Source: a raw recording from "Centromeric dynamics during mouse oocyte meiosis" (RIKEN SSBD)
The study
A collection of confocal time-lapses of mouse oocytes in meiosis, made to follow SUMO, PIAS ligases, Sgo2 and PP2A at centromeres, and centromeric cohesion.

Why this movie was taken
It is one recording of many, of a live oocyte expressing Sgo2-SunTag; no drug or other treatment is stated. Left panel: fluorescence, with Sgo2-SunTag in green and H2B-mCherry (chromosomes) in magenta, a maximum projection of 10 planes 2.5 µm apart, so depth is lost and objects at different heights can overlap. Right panel: transmitted light, middle plane only. The field is 30 µm at 0.085 µm per pixel, so only part of the oocyte is seen. There are 141 frames about 2.1 min apart, from 0 to 293.9 min; 9 are missing and black. The meiotic stage at the first frame is not recorded, and time zero is only the start of this file. Jumps of the whole field are probably the microscope re-centring on the chromosomes. Images are smoothed, gamma 0.8, with one fixed contrast per channel, so a weak channel can show mostly background; bleaching is uncorrected. Nobody chose the recording for what it shows, and it may be uneventful.

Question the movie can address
Where is the Sgo2-SunTag signal relative to the chromosomes, and do its distribution and the chromosome arrangement change over the recording?

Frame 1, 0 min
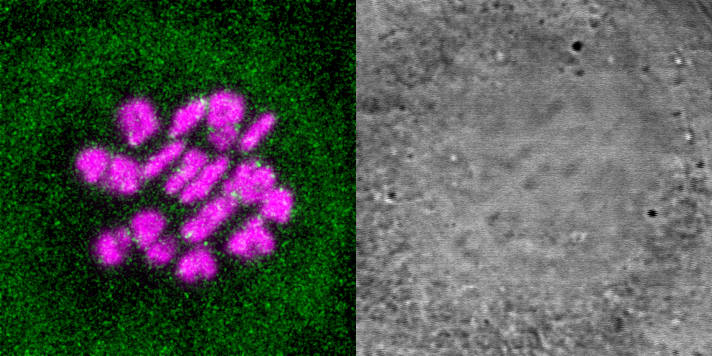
The system is a mouse oocyte in meiosis, whose chromosomes must be separated in two steps. In meiosis I, each of the 20 bivalents holds two homologs linked by crossovers and by cohesin along the sister arms. Known work shows that separase cuts arm cohesin at anaphase I, while Sgo2 recruits PP2A to keep the cohesin subunit Rec8 dephosphorylated near centromeres, so sister chromatids stay paired until meiosis II (PMC5612927). The recording asks where tagged Sgo2 sits on the chromosomes, and whether that changes as they rearrange.

The chromosomes, marked by H2B-mCherry, are already condensed into separate rods and rounder bodies, some overlapping in projection, and no nuclear boundary is evident, so the nuclear envelope has probably broken down. Several rods lie nearly parallel, as expected for bivalents under tension along a common spindle axis, so late prometaphase or metaphase I is likely. The group spreads over roughly 18 µm without a tight plate, perhaps because the spindle is seen obliquely; the stage is not recorded. The granule-poor zone around them probably holds that unlabelled spindle.

Sgo2-SunTag is mostly diffuse and grainy in the cytoplasm and dimmer around the chromosomes. About 16 weak foci stand above that grain on the chromosomes, mostly at ends and edges, and none do in the cytoplasm nearby. Mouse centromeres lie near chromosome ends, so these are probably centromeric pools, although too faint to assign one to every bivalent.

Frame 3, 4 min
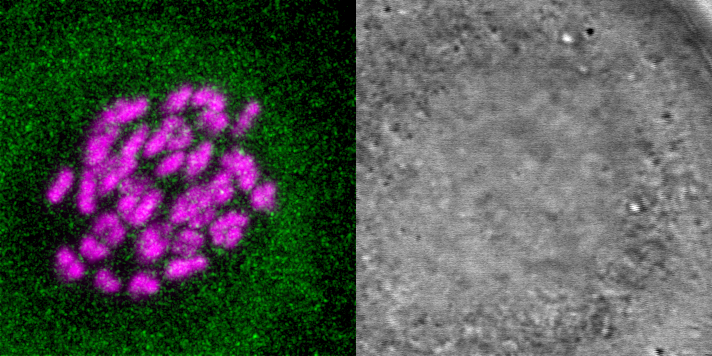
The oocyte has probably begun anaphase I, with bivalents coming apart into homologs. About 17 condensed bodies could be told apart at the start; by 2 min several had stretched or pinched, including a rod at the edge that became two lobes joined by a narrow neck. By 4 min there are roughly 25 to 30 smaller, mostly short rods. That exceeds the 20 expected for intact bivalents, so overlap clearing alone is a weak explanation, although refocusing could have added a few.

Separase is probably cutting arm cohesin while spindle fibres pull homologs poleward. Two separate sets are not yet clear, perhaps because the spindle is tilted and depth is flattened.

The Sgo2-SunTag foci fade at the same moment: about 16 stood out on the chromosomes at 0 min, 11 at 2 min and 3 at 4 min, while the cytoplasmic signal kept its level. A general dimming therefore cannot explain it, and centromeric Sgo2 is probably dispersing, although weak residual pools could be lost in the grain. In other work Sgo2 leaves the centromere region in late anaphase I (PMC12436617). The movie does not report whether centromeric cohesion is still protected.

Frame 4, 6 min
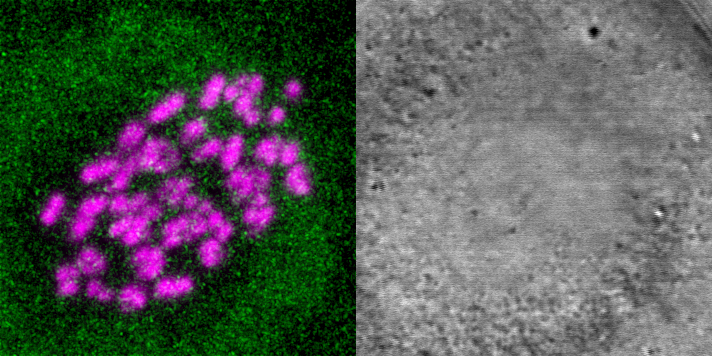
The oocyte is pulling its chromosomes apart along one axis, which strengthens the anaphase I reading. The chromosome group has lengthened from about 22 to 27 µm, while its width has not grown. Rods have also moved apart within it, and roughly 30 to 35 bodies can now be told apart, approaching the 40 expected once all 20 bivalents have split into homologs. A refocused view could separate a few overlapping rods, but would not easily stretch the group in one direction.

Kinetochore fibres and spindle elongation probably drive this together. Chromosomes still fill the middle, so the two sets are not fully parted, or they overlap because the spindle is tilted. One end of the axis points toward the nearby oocyte surface, where the set destined for the polar body might go.

Sgo2-SunTag foci are now essentially gone: at most one speck on the chromosomes exceeds the cytoplasmic grain, although the cytoplasm is as bright as at 0 min, when about 16 did. Centromeric Sgo2 has therefore fallen below detection as the homologs part, which need not mean that none remains.

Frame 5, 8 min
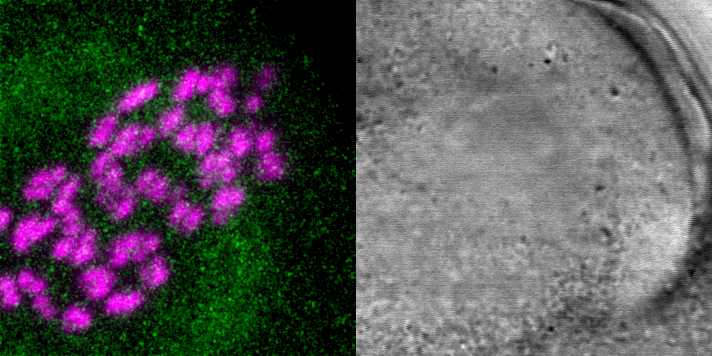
The oocyte has now resolved its chromosomes into two sets, so anaphase I is under way. A nearly chromosome-free band crosses the spindle axis where bodies filled the middle at 6 min. Tracking recognisable rods on either side, the sets moved about 3 µm further apart in roughly 2 min. This cannot come from the whole-field shift, which moves both sets alike. The set far from the surface runs out of view, so I cannot test for 20 homologs in each.

Spindle elongation and poleward pulling probably both contribute. The leading set now lies a few micrometres from the surface, on the likely polar-body side, though some of that apparent approach may be refocusing. The surface does not yet bulge.

Several bodies show two lobes side by side, as expected for sister chromatids freed along their arms but still joined near centromeres; overlap could look similar. Sgo2-SunTag remains cytoplasmic grain, with no focus to mark protected centromeres.

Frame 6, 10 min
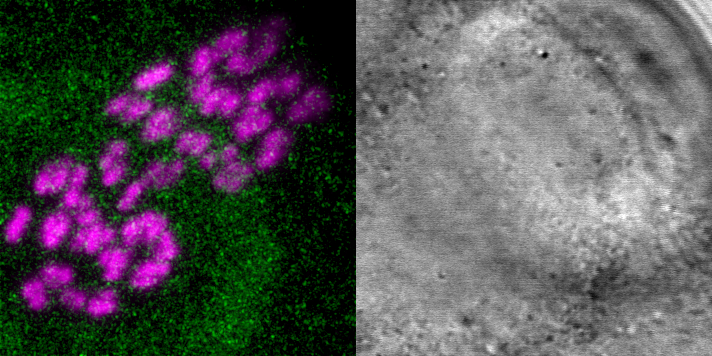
The oocyte is continuing anaphase I, but unevenly: the set nearer the surface is drawing ahead while several bodies trail in the gap. Matched against the far set, which cancels the field shift, the leading end advanced roughly 2 to 3 µm in 2 min. Three or four rods left in the midzone have hardly moved relative to that far set, so the band I called nearly clear at 8 min now holds stragglers. These may be homologs whose last arm connections resolved late or whose kinetochores pull more weakly; with depth flattened, they could instead lie above or below the midzone.

The far set is now more fully in view, with about 15 distinguishable bodies; overlap prevents testing for 20. Many are still two-lobed, compatible with paired sisters. Sgo2-SunTag stays diffuse, without distinct foci on these pairs.

The surface now lies farther out, but refocusing probably accounts for much of this, so I cannot call it a polar-body bulge.

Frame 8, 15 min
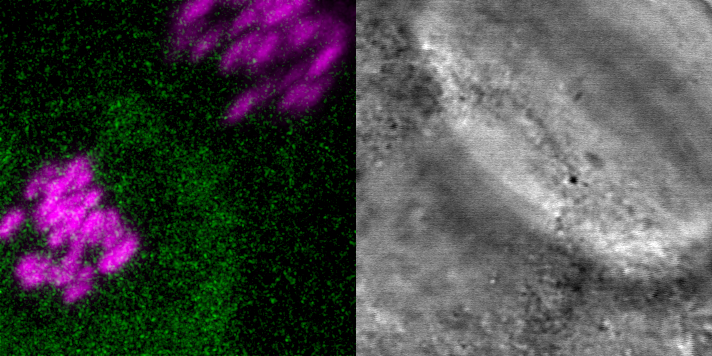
The oocyte has completed the separation into two chromosome sets, with the fastest parting coming last. At 13 min only about 3 to 4 µm separated the nearest chromosomes of the two sets; by 15 min the gap is about 11 µm and holds no chromosomes. The midzone stragglers were therefore late members, not lost chromosomes: two joined the far set and a thin, pale rod joined the leading set. That rod had lain end to end with a short rod at 10 min, so they may be homologs of the last bivalent to part, though overlap could mimic this.

With no bivalent left to tether the sets, spindle elongation probably drove the jump. The far set has also packed tightly, its rods aligned along the axis, as kinetochores probably converge toward the pole. Rods in the leading set look stretched along the axis, which movement during the stack may exaggerate.

Sgo2-SunTag still shows no centromeric foci. The oocyte margin has shifted, but no cleavage furrow is identifiable.

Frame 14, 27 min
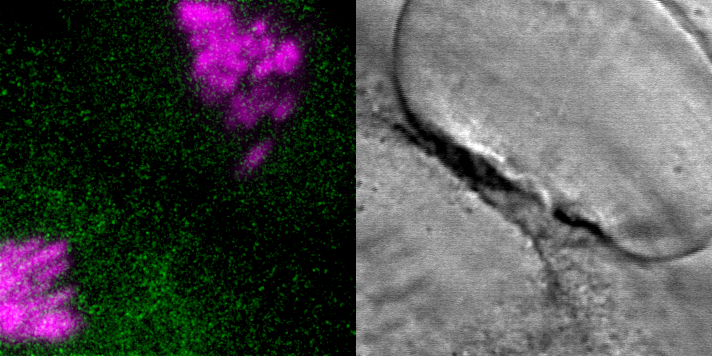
The oocyte is now extruding its first polar body, with the cytokinetic furrow closing between the two chromosome sets. The boundary was a smooth curve at 17–19 min, kinked by 21 min, and by 27 min deep clefts approach a narrow neck beneath a rounded body that contains the leading set. A cortical actomyosin ring guided by the unlabelled spindle midzone probably constricts here; whether the neck still connects the two cells cannot be judged. The margin shift at 15 min was therefore probably early protrusion, not just refocusing.

Chromosome separation has slowed: the gap widened from about 11 to 15–16 µm in 12 min. In the oocyte set, an outlying body rejoined and the rods packed into parallel fingers toward the midzone, as expected if kinetochores lead and arms trail. The pale rod I said had joined the polar-body set lags again, but appears to lie on the polar-body side of the furrow.

Sgo2-SunTag remains diffuse, stronger in the oocyte than the polar body, without resolvable centromeric foci.

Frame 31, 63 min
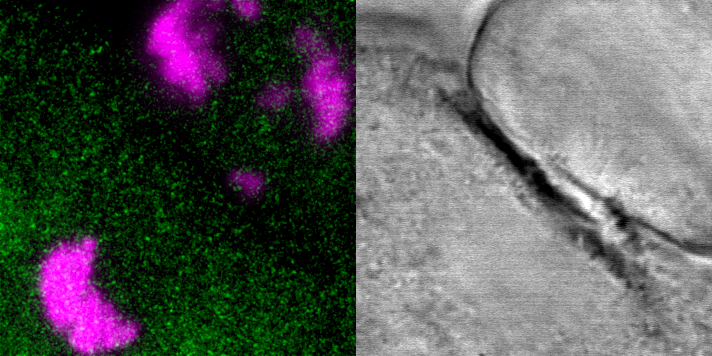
The oocyte has finished pulling its two chromosome sets apart and is resting between divisions: the gap stays near 15 µm, and the sealed-looking cleft runs along most of the polar-body contact. A residual bridge cannot be excluded. The oocyte's rods lost their separate outlines by 40 min, then bent by 63 min into a dense crescent about 11 µm long, lying across the old division axis with its hollow toward the polar body. Live imaging of mouse oocytes elsewhere places such maximal gathering in interkinesis, beginning about 40 min after anaphase I onset (PMC6680117), so this is more likely telophase I packing than a plate being built. The chromatin stays compact, matching the known absence of a full interphase between mouse meiotic divisions.

Polar-body chromosomes took another course: a clump became a ring-like group at 40 min, which opened by 46 min into two masses that are now about 12 µm apart. Smaller bodies remain between and above them, so dispersal fits as well as a division-like separation of sisters. The pale rod was left behind near the cleft and rounded up, apparently still on the polar-body side.

Sgo2-SunTag remains diffuse, with no centromeric foci.

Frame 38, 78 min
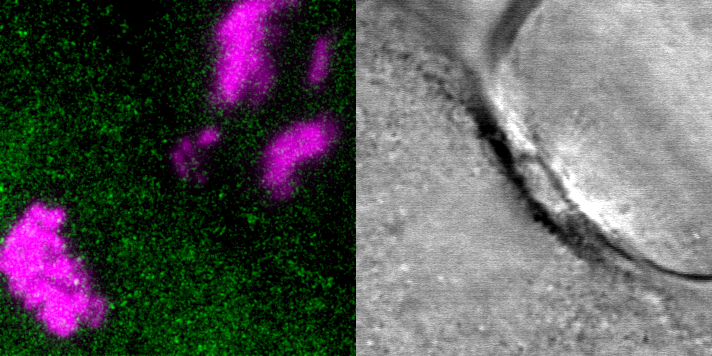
The oocyte's chromatin mass is swelling slightly while it stays gathered, as expected in interkinesis, which other work describes as about 40 min of partial decondensation after anaphase I (PMC6680117). Its projected area grows from about 51 to at least 62 µm² between 65 and 78 min, and the hollow facing the polar body fills between about 71 and 78 min. The crescent becomes a bar about 12 by 7 µm, still lying across the old division axis, with a lumpy edge and one body at an end. Rotation could also make it look broader. The bar shape alone is no evidence of a metaphase II plate, although a second spindle may already be assembling unseen.

In the polar body, the chromosome groups swing together by about 45° relative to the oocyte, probably carried by cytoplasmic or whole-cell rotation. The two large masses end about 10 µm apart, which weakens a continuing division-like separation, though tilt could shorten that distance. The pale body near the cleft stretches, while a second small body from between the two large masses closes on it, so the cluster of lumps seen beside the cleft by 78 min comes at least partly from this convergence.

Sgo2-SunTag shows only isolated specks over the oocyte bar, without persistent centromeric foci.

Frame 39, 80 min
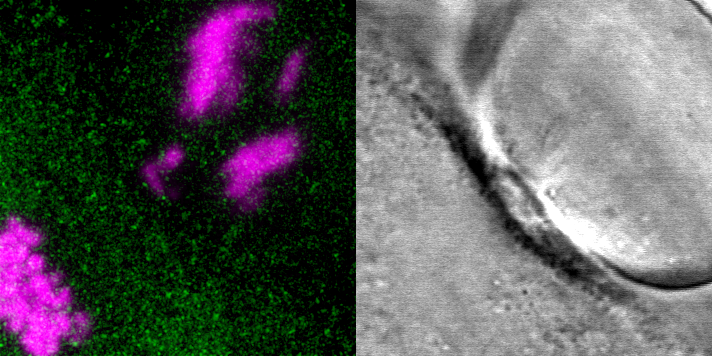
The oocyte's chromosomes kept their arrangement over these 2 min, since most of the displacement is shared with the cell boundary and is field movement. The bar, now partly out of view, still has a knobbly edge facing the polar body and the same body sticking out at one end. About 76 min after anaphase I began, this still fits interkinesis, with the chromosomes gathered but their individual outlines beginning to show, rather than a settled metaphase II plate.

The polar-body masses and the rod between them also keep roughly the same spacing. The hook at the end of the upper mass was mostly outside the earlier field, so it need not be new growth. The pale chromatin near the cleft remains two main lumps about 2.5 µm apart, the pale body and its neighbour, with no progressive separation. It partly overlaps a lens-shaped pocket in the cleft, perhaps trapped cytoplasm or perivitelline space, but projection cannot place it inside.

Sgo2-SunTag remains diffuse, without persistent foci on either chromosome set.

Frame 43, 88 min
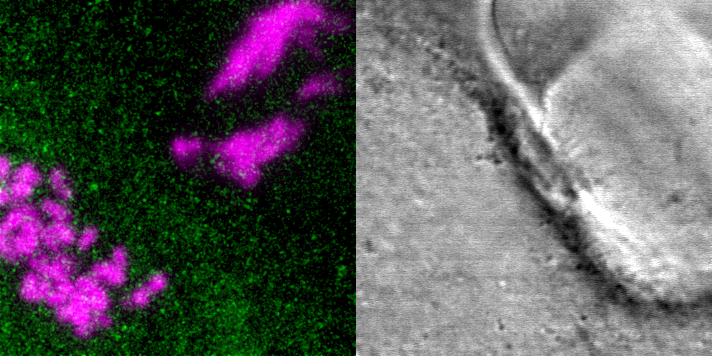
The oocyte enters prometaphase II, as its chromosomes come apart from the interkinesis mass into separate bodies. The bar is still dense at 82 min, but by 86 min gaps open through it, and by 88 min the part in view is broader, with about 15 bodies distinguishable and about 84 µm² of chromatin in projection against at least 62 µm² at 78 min. In other work individualisation marks the start of prometaphase II, about 80 min after anaphase I onset (PMC6680117), and this oocyte keeps that schedule. Paired sisters now probably begin to make, lose and correct attachments on a second spindle. The body at the end of the bar lies about 2 µm clear as a two-lobed rod, perhaps a sister pair. Rotation toward the viewer would also reveal gaps. No two sets form, so this is not anaphase II.

In the polar body, the upper mass and small rod tilt together by about 30°, suggesting continued rotation. The pale lumps draw together and nearly meet the lower mass, although overlap in depth could bring them together.

Sgo2-SunTag still shows no clear excess of foci on the newly separated bodies, so centromeric Sgo2 has not detectably returned.

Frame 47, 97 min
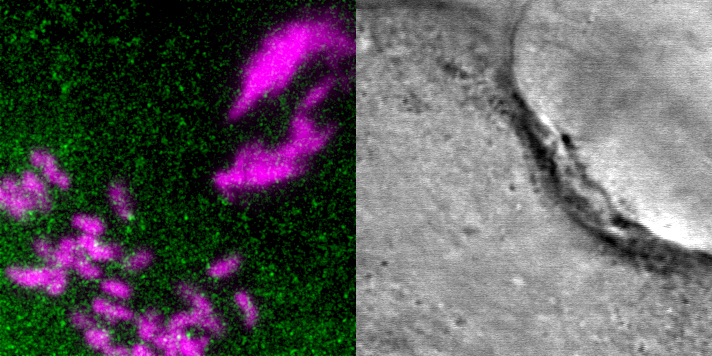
The oocyte's second-meiosis chromosomes are dispersing further, with rods leaving the cluster singly. At 88 min about 15 bodies were distinguishable; now there are roughly 20 to 25, spread over at least 22 µm and cut off by the field edge. Plate rotation alone now seems a weak explanation. Early prometaphase II fits: in other work chromosomes then run toward the spindle poles on immature attachments, a few as far as 15 µm from the centre (PMC6680117). No two sets form.

Intact sister pairs should number 20, so some chromatids may have separated early, but overlap and two-lobed pairs make the count uncertain. The outlying two-lobed rod gives way to two rods by 92 min, about 3 µm apart, then 4 µm by 97 min: either its sisters parted or a neighbour emerged.

Sgo2-SunTag shows a speck at one rod's tip and another on a central body, plausible centromeric sites and the first foci in this interval to rise above the cytoplasmic grain.

In the polar body, the pale lumps and small rod now appear continuous with the lower mass, which argues against progressive separation there.

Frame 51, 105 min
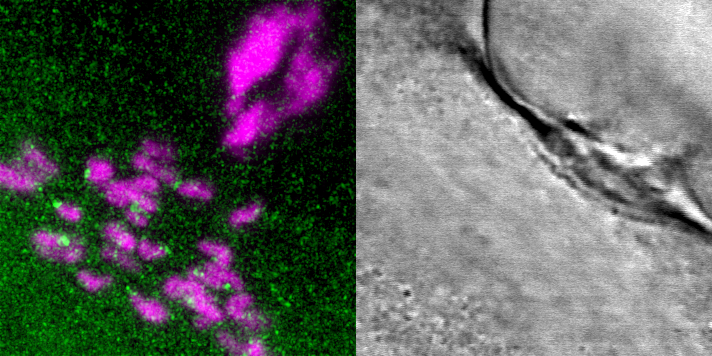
The oocyte is reloading Sgo2-SunTag on its second-meiosis chromosomes. A focus brightens at one rod's end at 99 min, and the number of foci on the chromosomes that stand above the grain rises from 3 to 7 at 86–94 min to about 12 at 99 min, 17 at 103 min and 23 at 105 min, when only about 3 would be expected from the cytoplasm. They mark rod ends or edges, as expected for mouse centromeres near chromosome ends. The nearby cytoplasm changes little, so brighter cytoplasm cannot explain the rise; better focus could contribute. The rise fits published work, in which Sgo2 disappears from centromeres in late anaphase I and reaccumulates strongly in meiosis II (PMC12436617), with recruitment in meiosis I depending on Bub1 and Mps1 kinases (PMC5612927). Their presence does not show that cohesion is protected.

The 20 to 25 bodies remain scattered as rods and lobed pairs, without a plate or two sets. The two outlying rods close from about 4 to 2 µm and touch by 103 min, which weakens my suggestion that they were parting sisters.

In the polar body, the lower mass turns alongside the upper one and their near ends almost meet, further arguing against a division-like separation.

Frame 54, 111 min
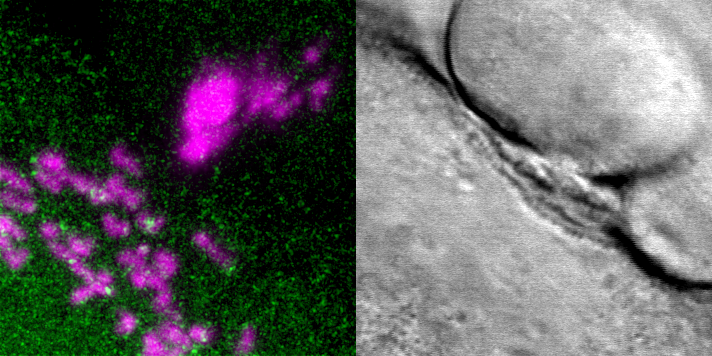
The oocyte keeps Sgo2-SunTag on its second-meiosis chromosomes, so the reloading is lasting and not one well-focused frame. Foci mark chromosomes in all four successive frames, about 13 to 23 above the grain each time, against 3 to 7 at 86–94 min. They include two bright spots about 1 µm apart on one body at 107 min, perhaps sister centromeres, and several rod ends at 111 min. They vary in brightness and some chromosomes lack a clear one, so I cannot measure loading per centromere, or test Rec8 protection.

The chromosomes keep rearranging: an arc formed by several bodies at 107 min has broken up by 109 min, and the group remains scattered over at least 25 µm, with neither a plate nor two sets. About 25 min after the chromosomes came apart, such movement is expected of prometaphase II, while kinetochores probably exchange immature attachments, though drift and rotation in depth contribute.

In the polar body, the lower mass merges in projection with the brightest upper chromatin by 111 min, while the paler side breaks into smaller bodies. Rotation or chromatin dispersal fits better than orderly sister separation. A second rounded compartment beside it comes further into view, mostly through field movement; it could be a polar-body lobe, and no chromatin is evident there.

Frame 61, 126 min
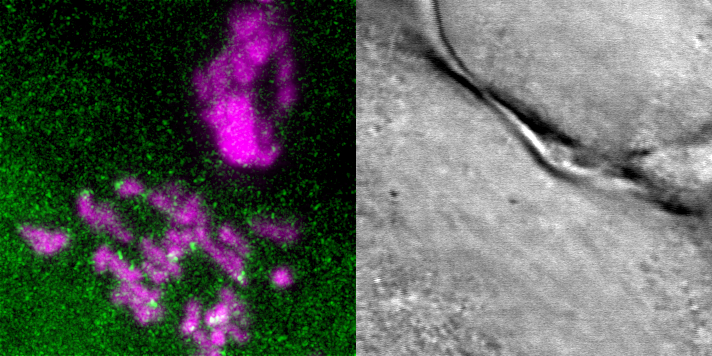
The oocyte's second-meiosis chromosomes partly regather, which suggests the spindle still exerts some organising force. They remain spread over at least 25 µm through 118 min. By 122–124 min most lie in a group about 15 µm across, many rods running roughly parallel, as expected if kinetochore fibres share an axis. By 126 min the group has loosened around chromosome-free gaps, with outliers at its sides, so the alignment did not hold and no plate forms. Rotation in depth could mimic some of this. About 20 to 25 bodies persist, giving no sign of progressive sister separation.

Sgo2-SunTag marks roughly ten or more sites at 122–124 min, mostly rod ends and junctions between rods, and several remain at 126 min. This strengthens the centromeric reading, although gathering chromosomes into focus could reveal more foci without new loading.

In the polar body, the paler chromatin swings into line with the bright mass, forming a partly looped body at least 14 µm long. Rotation with loosening fits better than orderly division.

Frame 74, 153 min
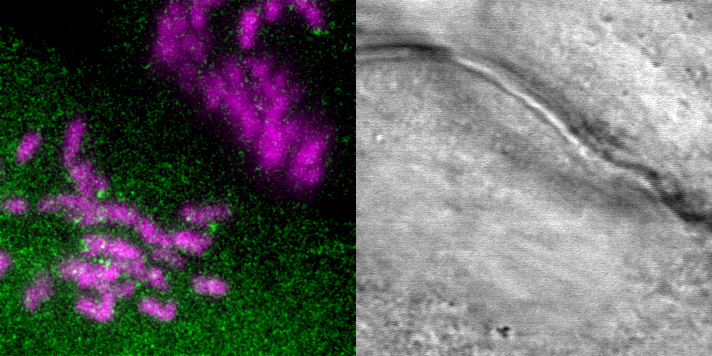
The oocyte's second-meiosis chromosomes keep cycling between brief order and disorder. Most gather into a group about 16 µm across at 130 min, open into a loop by 134 min and scatter by 139 min. Many rods again share a direction at 145 and 153 min, some end to end, but outliers remain and no plate forms. Only about 67 min have passed since the chromosomes came apart at about 86 min. Congression in mouse prometaphase II took 70 ± 20 min in other work (PMC6680117), so this is not yet a clear failure. Kinetochore fibres probably share an axis while many attachments are still being corrected; rotation in depth contributes. About 20 to 25 bodies persist, so there is still no sign of wholesale sister separation.

Sgo2-SunTag keeps marking a varying subset of rod ends and junctions, with as many foci as at 105–126 min, showing a lasting chromosome-linked pool.

In the polar body, the dense mass breaks up from about 139 min into dimmer lobes, with separate rods nearby by 153 min. The oocyte chromosomes do not dim comparably, so looser packing explains this better than bleaching. Its chromatin therefore includes condensed chromosomes. Sgo2-SunTag foci are no more frequent on them than in the grain, although the signal there is weak.

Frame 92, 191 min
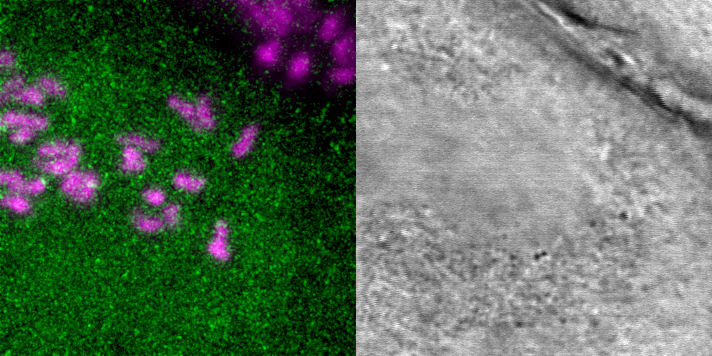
The oocyte's second-meiosis chromosomes gather once more, then disperse widely, so congression is now overdue: about 105 min have passed since they came apart, beyond the 70 ± 20 min reported for prometaphase II in other work (PMC6680117). Most form a dense cluster by 160 min, loosen by 166 min and lie as roughly parallel rods at 172 min, with outliers. By 185–191 min they sit apart over at least 20 µm, cut off by the field edge. About 15 bodies remain in view, several two-lobed or V-shaped, suggesting many sister pairs persist. They lie in and around a granule-poor zone, which probably holds the spindle; attachments may still be unstable.

Sgo2-SunTag marks many rod ends and junctions through 181 min, but few foci stand out at 189–191 min. The cytoplasmic signal near the chromosomes also rises abruptly as the field moves and more granules come into view, so a change of depth may explain much of this and loss from centromeres cannot be inferred.

In the polar body, compact bodies emerge from the lower mass by 185 min and are well separated by 191 min, supporting continued loosening into individual condensed chromosomes.

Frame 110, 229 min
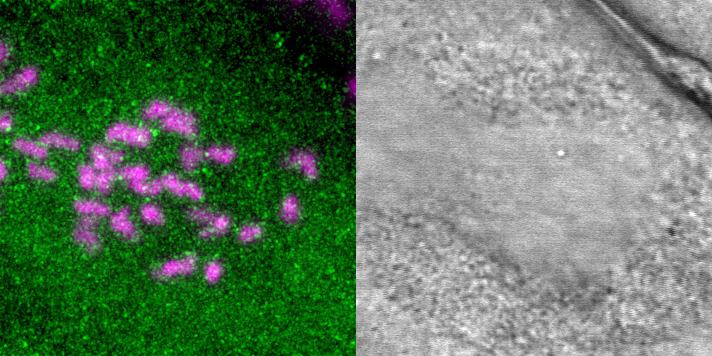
The oocyte's chromosomes repeat the same cycle, still without a metaphase II plate or two sets. Parallel rods form by 204 min, a looser array spans over 20 µm at 210 min, and a denser core by 216 min opens into an end-to-end chain by 223 min. That chain dissolves into a group with gaps by 229 min, more than 140 min after the chromosomes came apart. The rods fill the granule-poor zone, whose long axis, like many of the rods, runs roughly along the polar-body contact. This suggests that spindle microtubules orient them without yet holding them at an equator. A few outliers persist at one end, perhaps poorly attached.

With more of the group in view, roughly 25 to 30 bodies are distinguishable. This exceeds 20 intact pairs, so some sisters may have separated, but lobed pairs could inflate the count.

Sgo2-SunTag foci stand out again from 193 min, at junctions and rod ends, so the few at 191 min did not mark lasting loss. The cytoplasmic Sgo2-SunTag signal keeps climbing, by roughly a third between 197 and 229 min with the oocyte in steady view, so the oocyte is probably still making the tagged protein. Foci are fewer above this brighter background than before 185 min. Protection remains untested.

Polar-body chromosomes mostly leave the field after 204 min.

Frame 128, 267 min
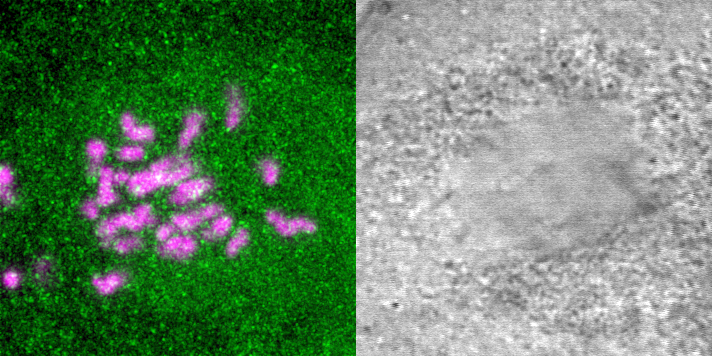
The oocyte now partly sorts its chromosomes toward a spindle equator, but the alignment stays incomplete. By 235 min a central column about 11 by 5 µm forms, its many parallel rods stacked side by side with their long axes across it, while others lie on both sides. A similar stack persists at 241 min, becomes a denser core by 254 min, skews by 260 min and is broader and gapped at 267 min. A core with stragglers at both ends suggests bipolar forces on some chromosomes and immature attachments on others. In other oocytes, pairs attached to both poles sit near the equator and pairs attached to one pole lie near that pole (PMC6680117). Rotation in depth may contribute. The granule-poor zone also looks shorter and more lens-shaped, perhaps a more compact spindle.

About 25 bodies remain at 267 min, without two sets, so anaphase II has not started.

Sgo2-SunTag foci mark rod ends and junctions at 235 min, stand out within the core at 254–260 min, and weaken by 267 min. Varying overlap and focus explain this as well as changing centromeric recruitment. The cytoplasmic signal continues its slow rise.

